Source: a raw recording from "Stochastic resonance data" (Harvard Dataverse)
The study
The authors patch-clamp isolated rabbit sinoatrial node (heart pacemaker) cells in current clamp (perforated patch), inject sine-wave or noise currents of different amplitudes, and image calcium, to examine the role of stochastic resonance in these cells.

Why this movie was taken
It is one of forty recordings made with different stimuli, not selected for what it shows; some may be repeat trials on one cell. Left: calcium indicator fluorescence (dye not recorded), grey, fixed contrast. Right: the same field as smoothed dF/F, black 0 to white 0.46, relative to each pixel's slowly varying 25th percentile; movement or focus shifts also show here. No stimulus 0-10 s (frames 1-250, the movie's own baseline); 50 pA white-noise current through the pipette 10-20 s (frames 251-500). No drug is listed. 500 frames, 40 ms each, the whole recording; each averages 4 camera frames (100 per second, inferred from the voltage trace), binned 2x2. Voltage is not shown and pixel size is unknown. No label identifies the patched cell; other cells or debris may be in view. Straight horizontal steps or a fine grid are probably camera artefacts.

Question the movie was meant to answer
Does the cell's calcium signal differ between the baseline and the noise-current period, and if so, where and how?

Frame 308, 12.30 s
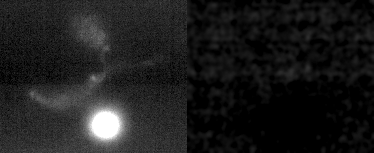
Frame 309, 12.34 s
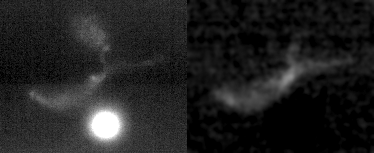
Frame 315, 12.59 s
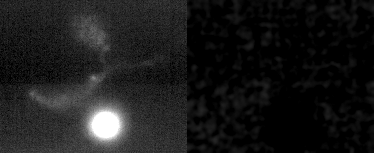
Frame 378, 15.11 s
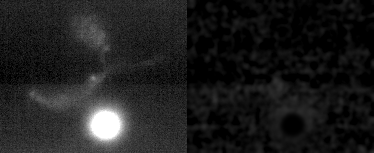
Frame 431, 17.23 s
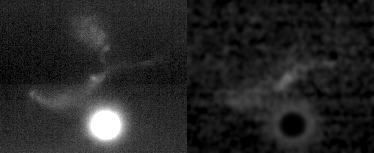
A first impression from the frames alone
Many small synchronous calcium rises but only one large transient under nominally constant noise amplitude. Most broad rises are small, brief and leave the outline nearly still. The one starting at 18.64 s is about four times higher than the 12.34 s event, lasts about half a second and produces a twitch. No intermediate size fills that gap. This suggests a threshold between subthreshold or partial responses and a full action potential, or action potentials meeting very different store loads. With a single large event, a true two-class distribution is not established. The same-amplitude recording 577 gave many nearly equal large transients, so excitability may differ between cells or trials.

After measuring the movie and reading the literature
Many small calcium blips, one full heart-cell beat
While a quiet heart pacemaker cell received a random electrical current, it showed about a dozen small calcium rises across the cell and just one large rise with a twitch, most likely near-misses and one full electrical beat, a pattern the study's own paper already describes.

What cannot be tested comes first: voltage is not supplied here, so whether any event is an action potential is inferred. One recording holds one large event.

What is seen. In 10 s without current this nearly silent pacemaker cell gives one clear whole-cell calcium rise, 0.12 dF/F at 0.88 s, and four fainter peaks. During noise current 15 small peaks appear, the largest 0.25 at 12.38 s. Twelve of 15 trace the whole cell better than any of 40 baseline peaks; three do not, and only five are near uniform along its length. At 18.6 s a slow foot leads into one event of 1.06 dF/F, four times the next largest, with about 16 times the area, longer lasting, and the only one with a twitch of about one binned pixel. The cell's tip and branch do not move beyond baseline jitter at any small event; the hub shifts slightly in six of 15. Nothing falls between 0.25 and 1.06. Clipping, duplicate frames, lamp changes, mask choice, movement and 40 ms averaging do not produce the gap. The first reader's description holds, with those limits.

What it most likely means. A dormant cell sits below threshold; noise enlarges linked voltage and calcium fluctuations, and once it fires fully with a transient and contraction. Uneven maps in ten of 15 leave room for local store release in some small events, and the 12.38 s event may be a small or failed action potential. Event size does not follow the preceding interval, a weak argument against differing store loads; the longest interval does precede the large event.

How general. A clear gap repeats in 1 of 5 other movies (607). Intermediates appear in 606 and 577, a near-continuous spread in 609, and 602 simply beats. A two-class law is not supported, and one large event cannot establish it here. Why 588 and 577 differ, whether cell, trial or loading, is untested.

What is known. The source paper (PMC13174630) reports that subthreshold signals in dormant cells grow under noise until action potentials fire, describes simultaneous voltage and calcium examples (Figures 7C, S8), and says noise-triggered action potentials vary in amplitude. Earlier work on awakening dormant cells shows small oscillations, small action potentials with small transients, then full ones (PMC8063038). What is left is a measured single example. The useful check is to plot peak voltage against calcium for every event from the deposited trace.

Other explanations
1. Some small events, above all f310, are small or failed action potentials (about 20% overall, about 40% for f310). For: abrupt rise (0.18 in one frame); small APs with small transients are documented in awakening dormant cells; slight hub shift at f310. Untested without voltage.
2. Full action potentials meeting different store loads (about 5%). Size does not follow the preceding interval: Spearman 0.22, p=0.43 with the big event, 0.04, p=0.89 without (15 and 14 events). That is a weak negative test. The big event does follow the 1.48 s interval, the longest between detected peaks, so refilling could add to its size. Caffeine not tested.
3. Spontaneous or local store release as the main source of the small events (about 15%). For: the baseline event at 0.88 s and uneven maps in 10 of 15. Against: more events during noise and 12 of 15 with whole-cell shape.
4. Artefact (<2% for the large event). Edge field unchanged at its peak (0.0700 v 0.0692, SD 0.0019) and maps trace the cell. For the three small peaks failing the shape test, noise or leftover decay cannot be excluded.
5. Two size classes as a general property of these cells: not supported, 1 of 5 other movies.

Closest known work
Nearest: PMC13174630 (opened, read in part; source paper). Same preparation, stimulus and explanation. Left as new: only the per-event size gap and twitch measured in this one recording, which is description, not a new finding.
PMC8063038 (opened; passages): guinea-pig dormant cells awakened by cAMP or beta-adrenergic stimulation, with simultaneous voltage and calcium. Small slow voltage oscillations with whole-cell calcium fluctuations, then small APs with small transients, then full ones. Differs in species and trigger, and shows intermediate sizes exist.
PMC9780451 (opened; passages): model of dormant cells giving subthreshold signals and firing only when brought to threshold; no noise-current experiment.
PMC8997967 (abstract only): dormant mouse cells awakened through Cav1.3.
PMC6402562 (not openable): not used as evidence.

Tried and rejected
First script failed on a missing module. Phase correlation for movement failed on an argument, replaced by template matching and rerun for all events with a local reference. My earlier wording that the small events all share the whole-cell shape, are near uniform and leave the cell still rested on part of them; testing all 15 narrowed it to 12, 5, and tip and branch only.
Tested and rejected as causes: saturation, duplicate frames, field-wide brightness change, movement inflating the peak, mask choice.
Averaging: 40 ms averaging keeps at least 80% of the peak of a 77 ms event and 89% of a 110 ms one, and 80 ms smoothing keeps 80% and 89%; it cannot turn a full transient into one four times smaller at the measured widths. It could hide much of an event of 40 ms or less (53% kept at worst). Background lag-1 correlation of 0.22 shows some temporal correlation, possibly depositor filtering. The 2x2 binning is far finer than the cell and the whole recording was used, so excerpting is not involved.
A z-score of the big event (18.9 linear, 5.5 log) is not used as proof of two classes, because n=1. Movies 616 and 617 not opened (limit of five).

